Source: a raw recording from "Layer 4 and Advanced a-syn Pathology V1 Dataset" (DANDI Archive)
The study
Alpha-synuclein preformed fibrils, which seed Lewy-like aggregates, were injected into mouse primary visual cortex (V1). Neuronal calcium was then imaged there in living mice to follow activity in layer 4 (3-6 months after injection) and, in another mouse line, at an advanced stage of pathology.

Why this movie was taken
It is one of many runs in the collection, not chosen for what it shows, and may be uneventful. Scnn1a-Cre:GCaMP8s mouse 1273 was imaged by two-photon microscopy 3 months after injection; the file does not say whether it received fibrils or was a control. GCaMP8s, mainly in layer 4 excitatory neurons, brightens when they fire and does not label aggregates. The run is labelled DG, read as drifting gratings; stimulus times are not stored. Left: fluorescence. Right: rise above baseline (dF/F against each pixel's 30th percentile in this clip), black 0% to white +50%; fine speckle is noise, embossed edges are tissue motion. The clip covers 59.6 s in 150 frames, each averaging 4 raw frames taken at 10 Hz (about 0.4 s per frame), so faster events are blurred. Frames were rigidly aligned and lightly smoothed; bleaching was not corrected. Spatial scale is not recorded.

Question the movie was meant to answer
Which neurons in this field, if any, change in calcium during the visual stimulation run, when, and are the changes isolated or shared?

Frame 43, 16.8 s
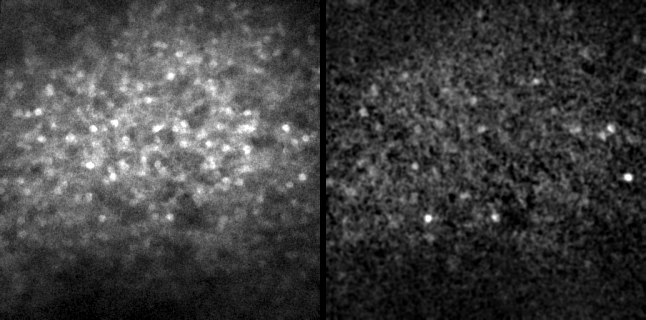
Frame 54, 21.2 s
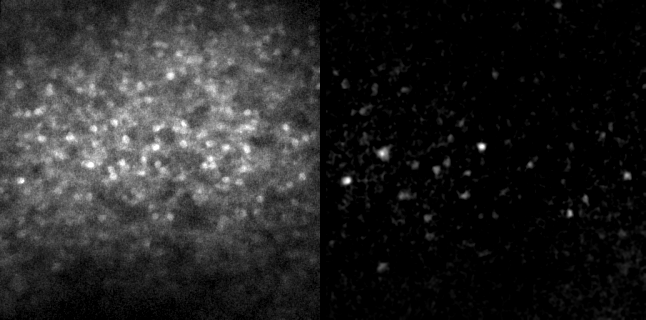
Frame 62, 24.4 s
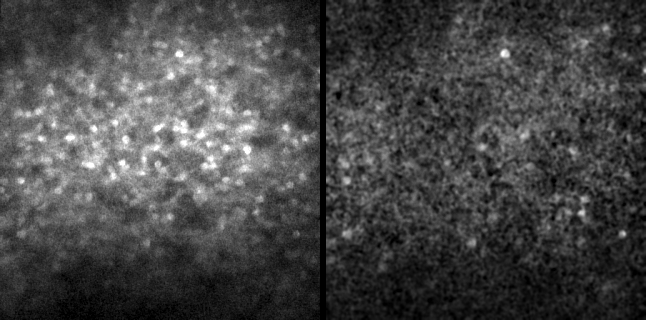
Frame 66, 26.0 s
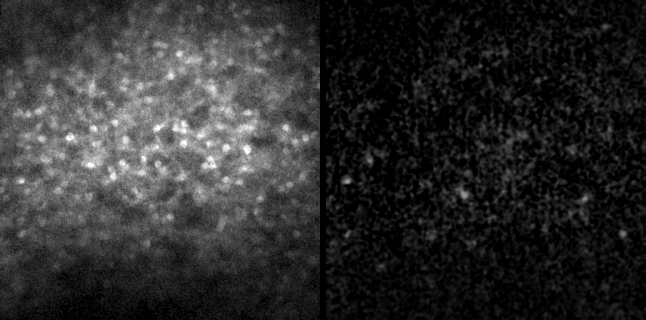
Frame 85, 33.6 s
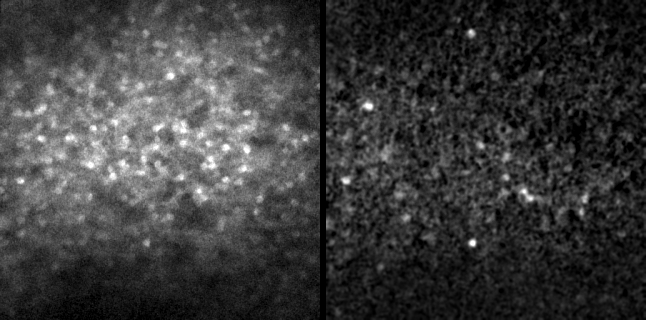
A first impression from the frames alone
Much the same distributed ensemble appears to be recruited in two successive rounds, near 25 s and 29 s. Seen in frames: by eye, several of the somata that stand out at 24.4-25.2 s reappear at the same places at 28.8 s. They are the left-margin soma, its neighbour toward the centre, the top-centre soma that burst at 24.4 s, and two cells on the right, one in the lower-right cluster. This qualifies the earlier summary that different neurons answer each round and no ensemble clearly repeats. Established knowledge: repeated or similar gratings recruit overlapping cells, and recurrent excitation can reactivate a recent ensemble. Inference: either two successive stimuli were the same or close in direction, or the network carried its recent ensemble into the next cycle. The second option would be more interesting because the group is spread across the field and some cells clearly fell silent in between.

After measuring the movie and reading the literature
Neighbouring activity rounds share many neurons
In this mouse's visual cortex 16 of 402 candidate cells brightened in both of two rounds four seconds apart, far more than chance, but 12 of the 14 neighbouring pairs of rounds in the clip also shared more cells than chance, so the pair is ordinary and does not show that a particular group was remembered or reactivated.

The test that would decide the cause, comparing cell overlap with grating direction, cannot be run: direction and timing are not stored.

What is seen is sound. Activity rises about every 4 s, and the rounds near 25 s and 29 s light up many of the same cell bodies. After neuropil subtraction, 16 of 402 candidate cells were active in both, against about three expected. Choosing cells by structure alone gives 18 of 356. But most did not fall silent between: 5 of 16 were below one noise unit in the gap and 10 of 16 below two. Of the five named cells, the top-centre cell and the two on the right returned to near baseline and fired again; the two at the left stayed about half raised.

The pair is not an exception. In this clip 12 of 14 neighbouring pairs share more cells than chance, but only 6 of 55 pairs five or more rounds apart do. This pair's population correlation is seventh of fourteen, although by count of shared active cells it is second of 105. All five other movies opened show the same neighbour overlap, including two without a clear 4 s rhythm.

Why neighbours are alike is untested and only partly constrained. In this clip cells respond before their best round nearly as much as after, once decay is removed, so leftover calcium is not the whole cause. Broad layer 4 tuning in print makes overlap between similar gratings expected. Against that, the quiet gap resembles the next round more than the previous round does, and holding it constant leaves a mean correlation of 0.125, 0.24 for this pair. There is no clear later recurrence in main, and two other movies stay forward-skewed. Slow activity, arousal or focus change must contribute; regions away from cell bodies show a weaker version.

Could the processing have made it? Averaging four raw frames smears only about 0.4 s, too little to join rounds 4 s apart. Display clipping affects one named cell. In-plane shifts are at most 0.5 px; axial drift was not measured, and two-photon sections can mix in out-of-focus signal. The 60 s excerpt is too short to show a repeating stimulus sequence.

A carried or reactivated ensemble is not excluded but has no distinguishing support. The first reader's alternatives are partly supported: similar stimuli are plausible, and slow persistence was missing. No source paper was found. Related results are in print, leaving nothing of general interest as new.

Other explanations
1. Same or similar direction in successive rounds, or directions in order: fits the lower-right cell's run of responses from 16 to 36 s and the near-symmetric profile in main. Against: as above, and profiles stay forward-skewed in rec_16238939 (0.16±0.04) and rec_16239325 (0.08±0.03) after decay removal. About 45%.
2. Slow persistent activity, arousal, residual calcium, shared background or small focus drift: fits the gap result, 11 of 16 shared cells staying at z of 1 or more in the gap, and the overlap in movies with no clear rhythm. Non-soma ROIs show lag-1 0.135 and 0.11 for this pair, so background may supply about a third. Axial drift was not measured directly. About 40%.
3. Network carries or reactivates a recent ensemble: not distinguished from 1 or 2. The forward skew in two other movies and gap-controlled 0.24 for this pair are compatible; in main the skew is 0.04±0.04 after decay removal. About 8%.
4. In-plane motion, repeated frames or display artefact: residual shift at most 0.5 px, all successive frames differ, overlap survives neuropil subtraction. Under 5%.
5. Fibril effect: not testable, treatment unknown. About 2%.

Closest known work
Nearest opened: PMC7092962 (passages). Mouse V1 gratings by depth: in layer 4 about 90% of cells respond, bandwidth is 42.6 degrees and the weakest grating response is 24% of peak. Same: gratings and layer 4; overlap between neighbouring directions is expected from this. Differs: no successive-trial ensemble test.
PMC8376248 (opened, passages): layer 2/3 ensembles to a repeated single-direction grating, stable over weeks. Differs in layer, known stimulus and timescale.
PMC10959658 (opened, passages): V1 population activity forms a circle with stimulus angle. Differs: known, densely sampled angles.
PMC8643497 and PMC11015011 (abstracts in searches only): not this observation.
Left as new: nothing of general interest; only the count of shared cells in this dataset.

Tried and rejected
Forward asymmetry as a mark of reactivation: 0.17±0.04 raw, 0.04±0.04 after decay removal in main; it persists in two other movies. Subtracting each round's preceding baseline removed cell-specific lag-1 similarity (-0.07), a measure biased down by the shared gap; with unshared gaps adjacent 0.218 against non-adjacent 0.137, and 0.05 at lag 1 after removing cell means. Recurrence at 32 or 48 s: none clear in main; one distant block in rec_16238939, a weak bump at lag 9 in rec_16239123. Matching cells across this mouse's movies: failed. Circular ROI choice: rejected, structure-only ROIs agree.

